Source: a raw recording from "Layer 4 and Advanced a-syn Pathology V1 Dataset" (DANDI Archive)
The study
Alpha-synuclein preformed fibrils, which seed Lewy-like aggregates, were injected into mouse primary visual cortex (V1), and neuronal calcium was later imaged there in living mice. One part covers layer 4 at 3-6 months after injection; this file belongs to the advanced-stage part, in Thy1-jRGECO1a mice.

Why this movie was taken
It is one of many runs, spontaneous or with visual stimulation, collected to follow V1 activity at a late stage. This is a spontaneous run from mouse 1218, 12 months after injection; the file does not say whether it received fibrils or was a control. Two-photon imaging shows jRGECO1a, a red calcium indicator in excitatory neurons that brightens when they fire; it does not label aggregates. Left: fluorescence. Right: rise above baseline (dF/F, 0 to +23%) in the same field, against each pixel's 30th percentile in this clip; fine speckle is noise and embossed edges are tissue motion. The clip is 59.6 s (150 frames, about 0.4 s apart), raw frames 1013-1612 of 3000 at 10 Hz, four averaged per frame, rigidly aligned and smoothed in time and space, so brief events are blurred. Bleaching is uncorrected. No scale is recorded; orientation may be rotated or mirrored. The excerpt was not chosen for its content.

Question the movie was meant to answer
What spontaneous calcium activity, if any, occurs in this V1 field, where and when?

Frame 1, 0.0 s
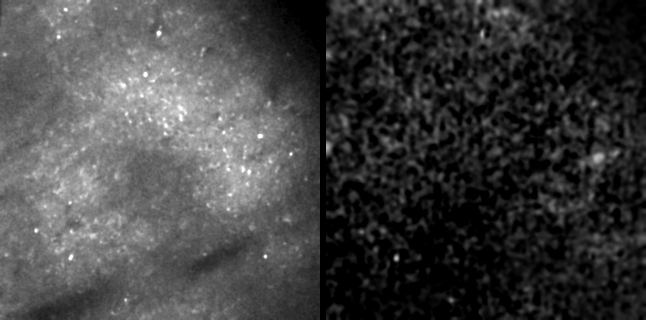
This is mouse primary visual cortex, where excitatory neurons, driven by visual input and by recurrent and long-range connections, also fire without a stimulus. Each spike opens voltage-gated calcium channels; calcium binds jRGECO1a, which brightens within tens of milliseconds and dims as calcium is cleared, halving in about 0.11-0.18 s in V1 cells of Thy1-jRGECO1a mice (PMC6181368). Activity could appear as compact flashes in somata or as diffuse rises in neuropil, the mesh of dendrites and axons. The run asks how much of this occurs spontaneously 12 months after injection, when seeded alpha-synuclein could have altered synapses and excitability, though this animal's treatment is unknown.

The indicator fills a grainy neuropil with few clearly outlined cell bodies. The small, intensely bright puncta are probably unresponsive jRGECO1a in lysosomes, known in these mouse lines (PMC6181368) and with this sensor in V1 (PMC4846379); in an animal this old, autofluorescent lipofuscin could add to them. They are not evidence of aggregates or firing. The elongated dark bands are probably shadows of overlying vessels.

At this moment the network is mostly quiet, with dF/F near baseline and dominated by noise. One compact patch near the side edge of the field, below the dark corner and away from the brightest puncta, is modestly raised and could be a neuron or dendrite whose calcium is already elevated; one frame cannot settle it. A smaller spot coincides with a bright punctum, so slight tissue movement could explain it.

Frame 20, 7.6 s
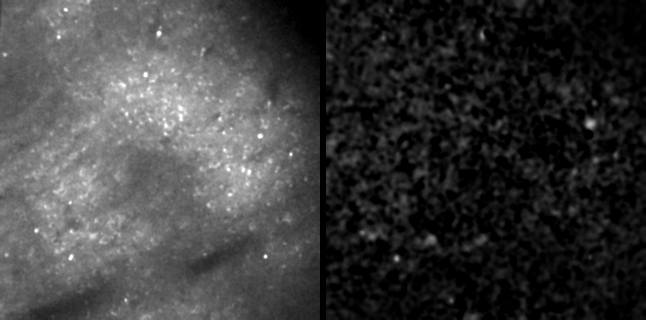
Three excitatory cells fire within 0.8 s of each other as the surrounding neuropil becomes active, the first clear population event. The patch at the corner-side edge has faded by 1.2 s, as expected when calcium is cleared, so it looks more like the tail of a transient, and the field then stays largely quiet. From 6.4 s a compact site among the puncta-rich neuropil brightens and peaks at 6.8 s; a second below it peaks with it, and a third near the corner-side edge peaks at 7.2 s, each rising roughly 10-30% above its surroundings. The first is almost gone by 7.6 s, while the third is still fading. It is distinct from the earlier patch and ring-shaped, with a dimmer centre, as expected of a soma whose nucleus holds little indicator. Weaker patches also rise across the lower tissue at 7.2-7.6 s.

A faint, broad rise begins in the upper half from 4.8 s, dips, then becomes field-wide at 6.8-7.2 s with the flashes. Shared synaptic input could drive both; the puncta barely change as the neuropil brightens, which argues against a change in focus. The lower punctum stays raised throughout, which argues against spiking there.

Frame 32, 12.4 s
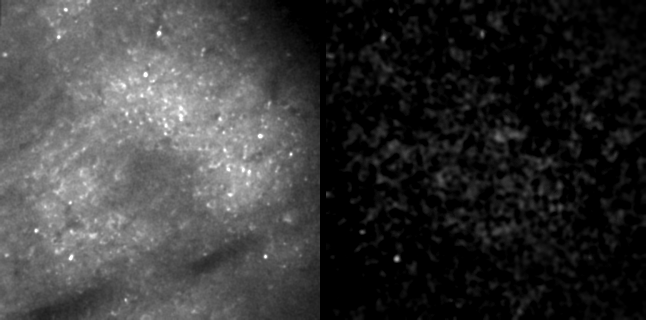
The V1 neuropil swells and collapses as a whole, while a few individual cells fire within it. The side-edge soma is quiet by 8.4 s, then brightens again at the same place, peaking at 11.2 s. Recurrence at a fixed position suggests one neuron firing intermittently, with calcium cleared in between. A lower site that was weak at 7.6 s is stronger at 10.0 s, though its closeness to a bright punctum leaves movement possible. By 12.4 s a new, slightly elongated patch is raised at the margin of the puncta-rich neuropil; its shape gives no clear soma.

Most of the tissue dims at 8.4 s, brightens first in its upper part at 9.2 s, peaks nearly everywhere at 9.6 s about 10% above that trough, and is dim again by 11.6-12.0 s before a more central return at 12.4 s. Synchronous input to the neuropil is the likeliest cause. The bright puncta, whose indicator does not respond to calcium, change by only a few per cent and not in step. Blood absorption would scale them equally, and a focus shift would change them too.

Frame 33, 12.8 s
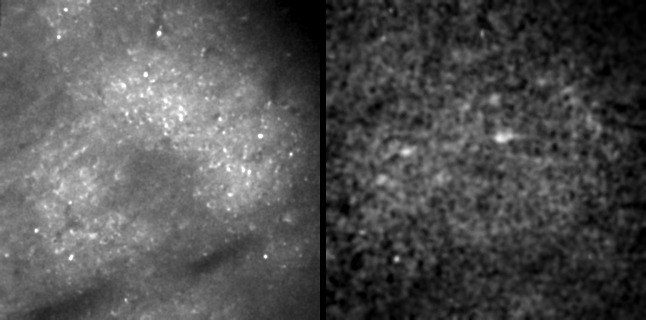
The whole field switches on together, and several excitatory neurons or dendrites fire within it. The neuropil rises by about 12% in 0.8 s, from its trough at 12.0 s to this frame, the largest swing so far. The elongated patch at the margin of the puncta-rich neuropil, already faint at 12.4 s, brightens sharply in place, which fits calcium building up over successive spikes. A second compact patch appears in the neuropil across the field where little was raised before, with weaker ones below it and among the puncta. The two strongest stand well above their surroundings, so the general brightening alone cannot explain them. Shared synaptic input could recruit them together, but one coincidence does not show coupling.

The thin extension from the marginal patch could be an active dendrite, but similar fine streaks run parallel to it at the field edge, so a line-scan artefact is equally plausible.

The tissue scarcely shifts during the rise and the puncta barely change, so synchronous activity in dendrites and axons is a likelier cause of the field-wide brightening than motion.

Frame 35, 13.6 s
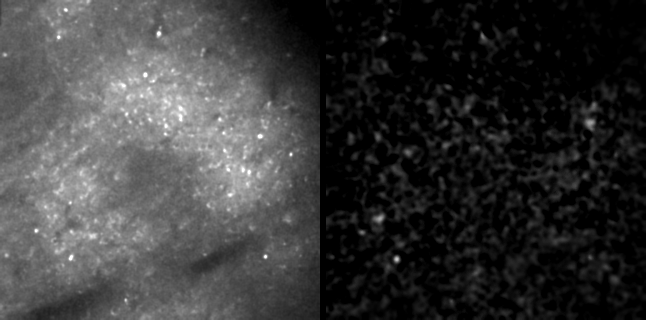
Local firing probably shifts from one set of excitatory cells to another while the neuropil signal collapses. The marginal patch and its partner across the field both stay raised at 13.2 s. By 13.6 s the marginal patch is lost and the partner is only a faint remnant, as expected if spiking stops and calcium is cleared. Two other sites emerge at 13.2 s and stand out as everything around them dims: one in the lower neuropil and one near the corner-side edge. The second is the ring-shaped soma that fired at 7.2 and 11.2 s, active again in the same place. Brightening against the general fall makes local calcium entry likely.

Most of the tissue falls to or below baseline within 0.4 s, especially in its upper part. With indicator that halves in under 0.2 s in this mouse line (PMC6181368), the end of a shared volley of input would be enough. The puncta hold nearly steady, so a focus change or blood absorption is unlikely to explain much of it.

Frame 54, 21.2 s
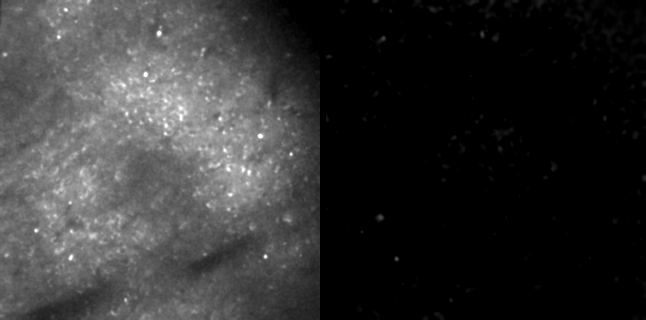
V1 excitatory cells keep firing at scattered sites, with two clear single-site bursts, then become almost silent. The lower neuropil site active at 13.6 s is gone by 14.8 s, and a small group among the puncta rises at 15.6 s. The best-isolated firing follows: at 16.4 s a compact site in the neuropil toward the corner-side edge flares, and at 16.8 s another peaks near the opposite side edge. Each reaches roughly 25% above its surroundings and both fade by about 17.6 s. Their distance and different peak times fit two separate cells. At 18.8 s a compact patch brightens near the persistently raised lower punctum, probably brief calcium entry into a soma or dendrite, and is lost by 20.0 s. Elongated streaks in the adjacent neuropil then are probably motion, as the tissue shifts slightly at that moment. By 21.2 s the 13.6 s site is weakly raised again in the same place, which suggests intermittent firing by one cell.

The broad signal favours the upper tissue at 14.8 s and the lower at 16.0 s, with peaks at 15.6 and about 17 s, then falls below baseline almost everywhere by 18.8 s and mostly stays there. Reduced neuropil input is the likeliest reason.

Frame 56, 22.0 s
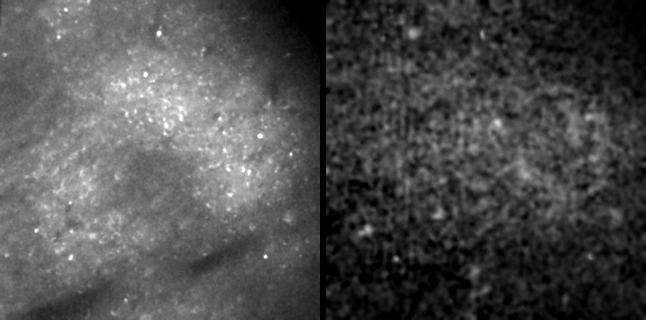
Excitatory neurons fire at several scattered sites as the neuropil switches back on, ending the near-silence within 0.8 s. The weak lower neuropil site seen at 21.2 s is lost by 21.6 s, while a patch just beside a nearby bright punctum appears and strengthens by 22.0 s. It is the place that was active at 10.0 s, so one cell may be firing again, though the punctum makes movement possible. By 22.0 s a compact patch also stands out in the upper tissue, clear of the brightest puncta, so local calcium entry is likelier there. Another, among the puncta, is the site that flashed at 6.8 s. A diffuse patch near the inner margin of the puncta-rich neuropil meets a thin oblique line, perhaps a dendrite.

The broad rise starts weakly in the upper and central tissue at 21.6 s, then spreads, gaining about 9% over the level at 21.2 s and staying weakest near the lower vessel shadows. The puncta neither dim, soften nor shift, so shared input to dendrites and axons fits best. Only a few local sites stand out within it.

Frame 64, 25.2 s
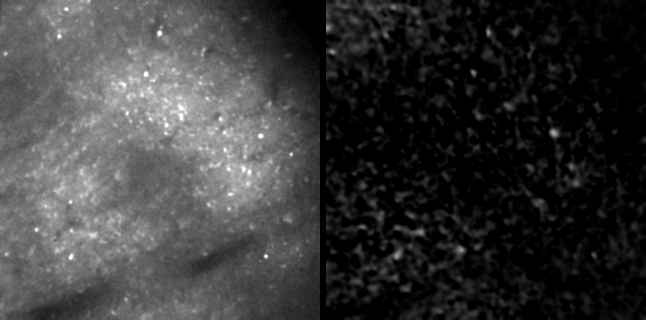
V1 excitatory cells move from isolated firing to the strongest clustered activity so far, then fall nearly silent. The site among the puncta flares at 22.4 s while neighbouring puncta do not, so calcium entry into one cell is likely. It is lost by 23.2 s, along with the upper patch, after another site nearer the corner-side edge peaks at 22.8 s.

At 23.6 s several compact patches brighten together in an oblique band from the opposite side edge to the puncta-rich neuropil, with others at the lower margin, as the neuropil reaches its highest level yet. Most persist at 24.0 s, when one more joins at the inner margin; at 24.4 s sites in the lower tissue and the lower margin peak. This staggered, site-specific recruitment fits shared input driving a local ensemble. Tissue does shift from 24.0 s, so the later patches and the streaks in the lower neuropil are less secure than those at 23.6 s.

By 24.8 s nearly all have faded, and by 25.2 s the broad signal is back near baseline, as expected when input stops and calcium is cleared. One compact patch beside a punctum stands out in the place that flared at 16.4 s, probably the same cell firing again.

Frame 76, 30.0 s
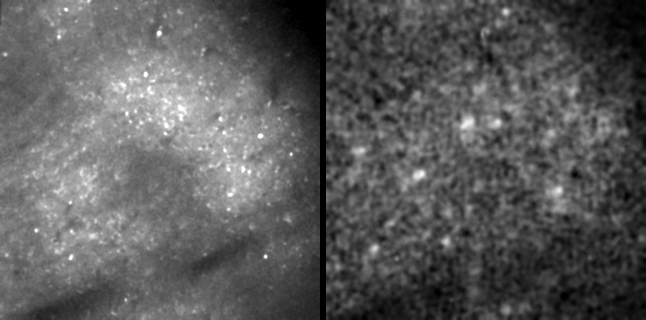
V1 excitatory neurons fire in successive local groups, fall quiet, then become active again. At 26.0 s one patch flares in the neuropil across the field from the puncta-rich region, nearly 40% above its surroundings, at the place that rose at 12.8-13.2 s. It has weaker neighbours and a separate site among the puncta. By 26.8 s these are gone or faint, and the strongest signal is near the corner-side edge, where the ring-shaped cell active at 7.2, 11.2 and 13.6 s fires again. Its bright rim and dim centre fit a soma with an indicator-poor nucleus. A smaller site just below it, the patch seen at 0.0 s, brightens with it. All are gone by 27.6 s, as expected after calcium clearance.

The broad signal holds a modest plateau from 26.0 to 28.4 s, then sinks. At 29.2 s, as the lower tissue falls below baseline, one neuropil site stays raised, and it strengthens in place by 30.0 s, which favours local calcium entry. A pair in the puncta-rich neuropil, faint at 28.4 s, is also prominent again. The broad rise of about 8% between 29.2 and 30.0 s comes with no visible shift and steady puncta, so shared input is the likeliest cause. A patch toward the corner-side edge overlaps a punctum and is less secure.

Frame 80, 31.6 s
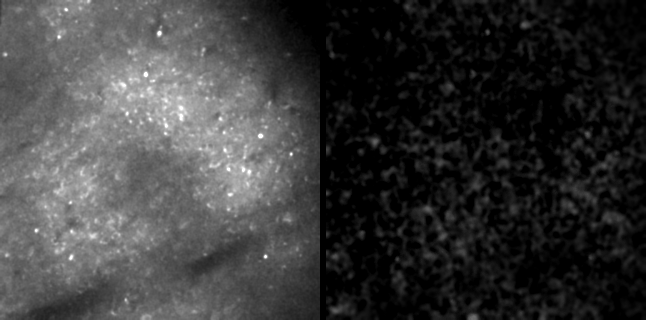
V1 excitatory cells probably finish one local burst before the field falls quiet. In the puncta-rich neuropil the pair from 30.0 s splits: one member fades by 30.4 s while the other, the site active at 6.8 and 22.4 s, peaks alongside a newly raised neighbour. Different time courses in adjacent structures fit separate bouts of firing, although the dark spot between the latter two could mark a displaced punctum. By 30.8 s these are weak and a patch toward the corner-side edge, between puncta, is raised instead; it too has faded by 31.2 s.

At the lower margin one site peaks at 30.4 s and another brightens at 31.2 s as the tissue around it dims. The second occupies the place that flared at 24.4 s, and a small rounded outline there at 31.6 s could be a soma, but the field edge cuts it off and motion can distort signals there.

The broad signal drains away over about 1.2 s, dropping below baseline most completely in the upper tissue. The tissue holds still and the puncta stay nearly as bright, so declining neuropil input and calcium clearance explain this better than an axial shift.

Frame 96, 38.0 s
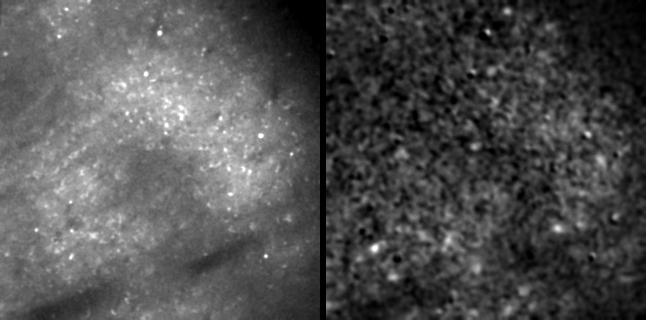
V1 excitatory cells return from quiet through weak, scattered firing to a stronger bout. Faint patches come and go in the lower neuropil at 32.8-34.4 s, and at 35.6 s three or four compact sites there are raised together, one of them where firing was seen at 13.6 s. By 36.0 s, with much of the tissue toward the dark corner below baseline, a compact site at the inner margin of the puncta-rich neuropil is raised. It peaks in place at 36.8 s and has fallen to roughly half by 38.0 s, a slow course that suggests spiking continued for one to two seconds.

The small rounded outline at the lower margin, doubted at 31.6 s, is raised at 36.0 s and flares strongly at 36.8 s with a dimmer centre, so a firing soma there is now likely, though it remains cut off. A neighbour at the margin peaks at 36.4 s. By 38.0 s the rounded outline is lost, and other sites stand out in the lower neuropil, strongest at 37.6 s, and toward the corner-side edge, suggesting a change of active cells.

The upper-corner brightening at 34.8 s is probably edge motion. The broad rise at 36.8 s probably includes neuropil input, but around 37.6-38.0 s several puncta darken and show paired light and dark edges, so displacement disturbs the signals then.

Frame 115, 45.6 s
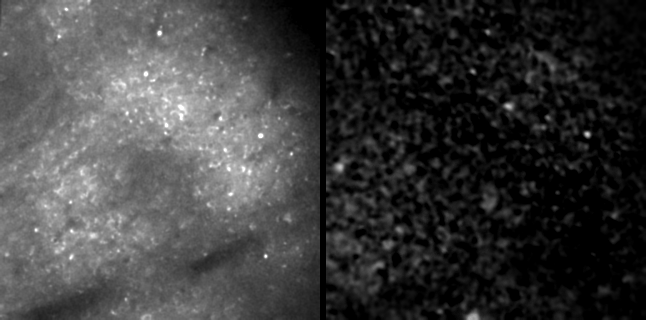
V1 excitatory cells fire one after another at separate sites, with the clearest isolated flashes so far, and two strong population events follow. The rounded structure at the lower margin flares again at 39.2-39.6 s, is faint at 40.4 s and peaks once more at 44.8-45.2 s. Repeated activation of this ring-like outline strengthens the case for one intermittently firing soma, though the field edge still cuts it off.

At 40.0-40.4 s two compact sites, one at the upper edge and one at the inner border of the puncta-rich neuropil, flash and outlast the falling broad signal, so a field-wide focus shift explains them poorly. The inner one is ring-shaped, as a soma would be. Both are lost by 41.6 s, when a pair among the puncta is bright instead, the stronger nearly 40% above its surroundings at its peak. A lower neuropil site, weak at 41.6 s, peaks at 43.2-43.6 s with several neighbours, then collapses by 44.4 s, as expected for a burst followed by calcium clearance.

The broad signal rises mainly in the lower tissue at 41.6 s and peaks field-wide at 42.8 s. It falls to baseline at 44.0 s, returns within 0.8 s to its highest level of the clip so far at 44.8 s, and drains by 45.6 s. The puncta barely change through this second swing, so synchronous neuropil input is the likeliest cause.

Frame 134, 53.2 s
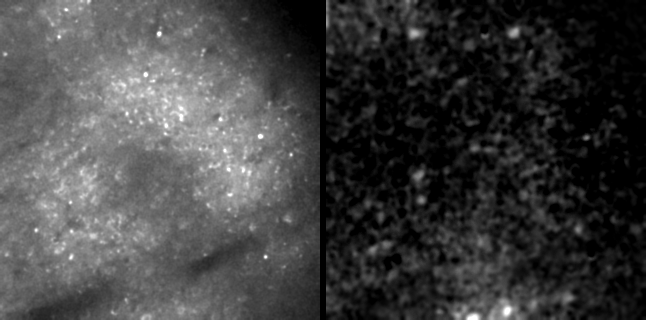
V1 excitatory cells re-engage from near-silence, with local firing that peaks at different sites at different times. Almost the whole field is below baseline at 46.8 s. By 48.0 s a broad rise, strongest in the lower tissue, accompanies patches in the lower neuropil and a bright site at the lower margin, beside the rounded outline. At 48.8 s these two margin sites and a lower neuropil site peak together while the broad signal is already falling, so shared input to a few cells fits better than a return to focus. At 50.0 s a compact site in the upper tissue flares alone, but it lies beside a bright punctum.

The best-isolated event follows. A lower neuropil site, weak at 50.8 s, flares in place at 52.0 s while the tissue around it is at or below baseline, and is lost by 53.2 s. It lies clear of the brightest puncta, so calcium entry during a burst, then clearance, fits better than a focus shift. The place had fired before, at 35.6 s.

By 52.8-53.2 s the rounded outline and its lower-margin neighbour are both raised again, as at 48.8 s. Two cells may be firing together, though motion at the edge could link them. Of two upper patches, one was weakly raised at 46.8 and 49.6 s, suggesting intermittent firing. The upper-corner brightening at 50.8-52.0 s probably reflects edge motion.

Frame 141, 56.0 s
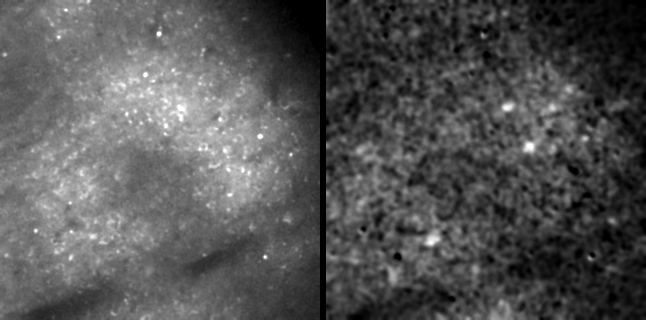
V1 excitatory cells pass firing between separate local groups, with little overlap. The two lower-margin sites fade over 0.8 s, and the two upper patches last slightly longer before fading too, as expected when spiking stops and calcium is cleared. At 54.0 s a small cluster toward the corner-side edge brightens and remains at 54.4 s as most tissue falls below baseline. Puncta lie nearby, but the cluster includes the ring-shaped soma and the 16.4 s site, both seen firing before, so renewed firing is likelier than movement.

More evidence comes next. Two lower neuropil sites are already raised at 55.2 s, when the field is nearly silent, and both strengthen by 55.6 s. One then stays bright while the other fades by 56.0 s, despite rising surroundings; these separate time courses fit different cells or dendrites. Two sites in the puncta-rich neuropil strengthen from 55.6 to 56.0 s, the upper one overlapping bright puncta and so less secure.

The field-wide rise after 54.8 s, about 8.5% in 1.2 s, probably reflects shared neuropil input. Embossed puncta show that the tissue also shifts a little, which mainly affects the sites overlapping puncta.

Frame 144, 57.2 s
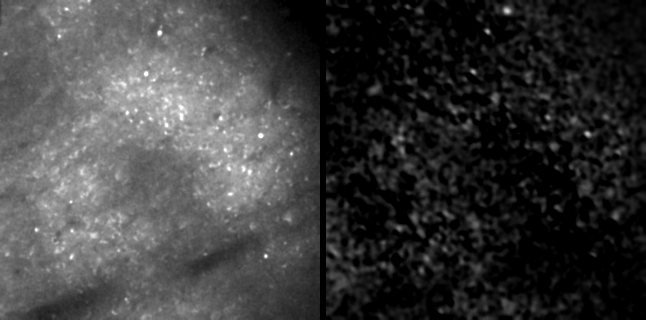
V1 excitatory cells end these local bouts one at a time before the field falls nearly silent, with one cell or dendrite still active. By 56.4 s the lower neuropil site and the upper of the two sites among the puncta have dropped sharply, although the broad signal is at its highest of this bout. The inner site stays bright, then shrinks to a small remnant by 56.8 s. These staggered declines fit separate bouts of spiking followed by calcium clearance.

A compact patch at the upper edge appears at 56.4 s, is stronger at 56.8 s and is still raised at 57.2 s, when most tissue is near or below baseline. It lies clear of bright puncta, so local calcium entry is likelier than a focus shift, and it occupies the place that flashed at 40.4 s, probably the same cell firing again.

The broad signal collapses from 56.4 to 57.2 s. The puncta shift slightly during the fall, but a small sideways displacement can hardly dim a whole field by about 7%, so ending neuropil input is the likelier cause.

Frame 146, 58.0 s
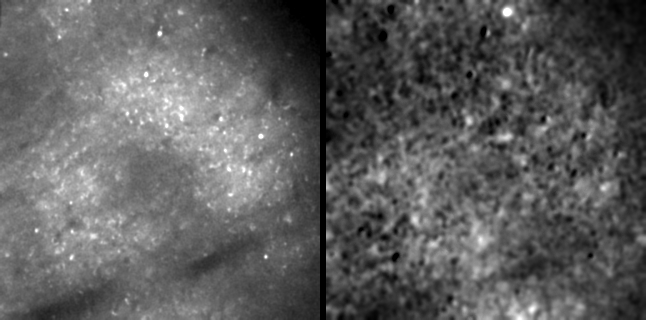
One V1 excitatory cell or dendrite at the upper edge keeps firing and intensifies as the neuropil switches on around it. Its compact patch, raised since 56.4 s, persists in place through the near-silence at 57.2 s and becomes the strongest signal in the field by 58.0 s. Lasting about 1.6 s and growing late, it fits calcium building up over repeated spikes better than decay after one brief burst. Because it outlasted the broad collapse, a field-wide focus shift explains it poorly.

Lower-margin tissue begins to rise at 57.6 s and holds several bright patches by 58.0 s, near the sites active at 53.2 s. A small focus within a diffuse halo also emerges near a vessel shadow. Shared input could recruit these together, with the halo perhaps active neuropil.

The broad rise starts in central and lower tissue, then reaches most of the field, gaining about 7% in 0.8 s. Puncta are slightly dimmer than usual here, so some displacement is present. They do not follow the rise itself, though, and synchronous neuropil input remains the better explanation.

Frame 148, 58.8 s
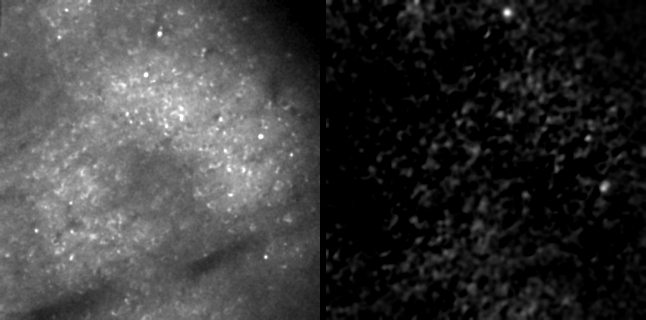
Two V1 excitatory cells or dendrites stay active as the rest of the field falls quiet. The upper-edge patch holds through 58.4 s and is only somewhat weaker and smaller at 58.8 s. Raised for about 2.4 s, it fits a prolonged run of spikes whose calcium is perhaps now being cleared, though its decay is not yet complete. A site toward the corner-side edge, weak and diffuse at 58.0 s, sharpens into a compact flash at 58.4 s while its surroundings dim, and it remains raised at 58.8 s. It lies clear of the brightest puncta, so local calcium entry is likelier than a focus shift.

The lower-margin patches and the halo's focus weaken by 58.4 s and are essentially lost by 58.8 s, together with the broad signal. Their shared timing makes independent firing there less certain.

The broad fall is fastest after 58.4 s. Puncta regain only a little brightness while the neuropil loses about 8% from 58.0 to 58.8 s, so reduced neuropil input probably dominates over any refocusing.

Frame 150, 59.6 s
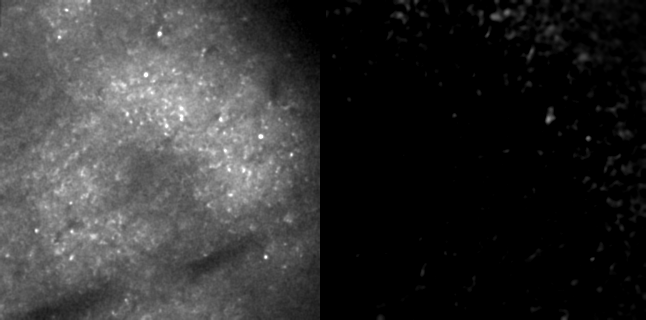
The two V1 excitatory cells or dendrites that outlasted the broad signal stop firing almost together. By 59.2 s the upper-edge and side-edge patches are fading, and by 59.6 s neither stands out as a compact site. Measured against their surroundings both decline in steps, the upper one from about 29% at 58.4 s to 7% at 59.6 s, so calcium clearance after spiking slows is the likely cause. The fall of the whole field below baseline at the same time makes them look fainter than they are.

One site in the puncta-rich neuropil, weak at 59.2 s, strengthens and elongates by 59.6 s against this fall. It could be local calcium entry in a dendrite or small group of processes, but it lies against a bright punctum, so displacement is equally plausible. The weak rise toward the dark upper corner is probably edge motion.

The clip thus ends in near-silence. Its activity has two levels: brief firing of single cells at recurring sites, and field-wide neuropil swings that are probably synchronous input. None of it can be attributed to alpha-synuclein.

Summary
Excitatory neurons in V1 fire without a stimulus through recurrent and long-range input; spikes admit calcium, which brightens jRGECO1a until it is cleared. Over this minute activity had two levels. Single cells fired at fixed sites, mostly for 0.4-2.8 s, and several sites fired repeatedly: a ring-shaped soma near the side edge below the dark corner (7.2, 11.2, 13.6, 26.8, 54.4 s), a site among the puncta (6.8, 22.4, 30.4, 44.8 s), the upper edge (29.6, 38.0, 40.4, 44.8, 56.4-59.2 s), the lower neuropil (13.6, 35.6, 43.6, 52.0, 55.6 s) and a rounded soma at the lower margin (clearly at 24.4, 36.8, 39.6, 45.2, 48.8 s). Among the best-isolated were 16.4-16.8 s and 26.0 s.

The second level was a neuropil signal spanning nearly the whole field. It rose by up to about 12% in 0.8 s and collapsed as fast, peaking at 7.2, 9.6, 12.8, 15.6, 24.0, 30.4, 42.8, 44.8, 56.4 and 58.0 s, with near-silence at about 19-21, 46-47 and 59.6 s. The calcium-insensitive puncta did not scale with it as blood absorption would require, and it did not follow tissue displacement. Synchronous input to dendrites and axons is therefore the likeliest cause.

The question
The movie answers this largely. Spontaneous activity occurs as sparse firing at scattered, recurring sites and, probably, as population-wide neuropil events every few seconds. The two are linked: local flashes are several times more frequent when the neuropil signal is high, yet only a handful of sites stand out at once. Good evidence for independent local firing is activity that opposes the broad signal: flashes at 40.4 s, a lower neuropil flare at 52.0 s, two lower neuropil sites diverging at 55.2-56.0 s, and the upper-edge patch outlasting the collapse at 57.2 s. Several active sites light up as rings with a dim centre, so somata are involved; others have no clear shape and could be dendrites. Firing rates cannot be given. Nothing can be attributed to alpha-synuclein, because this animal's treatment is unknown and similar broad swings occur in another run of this mouse, where the tissue barely moved, and in another mouse.

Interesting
1. The broad signal rises within a second, sometimes starting in one part of the tissue, and twice peaked only 2 s apart (42.8 and 44.8 s). It is probably neuropil calcium; in mouse V1 such fluctuations are coherent over at least 200 µm and depend on brain state (PMC5519560). What drives it here is a guess: arousal, movement or slow cortical up-states. A small axial contribution is not excluded. Pupil and running records with a calcium-insensitive fluorophore would separate these.

2. The rounded lower-margin soma and its neighbour are raised together at about 36.4-36.8, 45.2, 48.8 and 53 s, but each also fires alone. They may share input. Recurrence is secure; coupling is a guess, because both also favour times of high neuropil activity. Recentring the field, extracting traces from all 3000 raw frames and testing coincidence against shuffled data would help.

3. Bright puncta crowd one neuropil region and lie against several cells that fire. They are probably lysosomal indicator, perhaps with age-related lipofuscin, which reached most cortical neurons in 18-month-old mice (PMC10067636). Their clustering could mark differing expression or degradative load. The clustering is clear, its cause uncertain. Emission spectra, with LAMP1 and phospho-synuclein staining of the same tissue in fibril-injected and control mice, would test this.

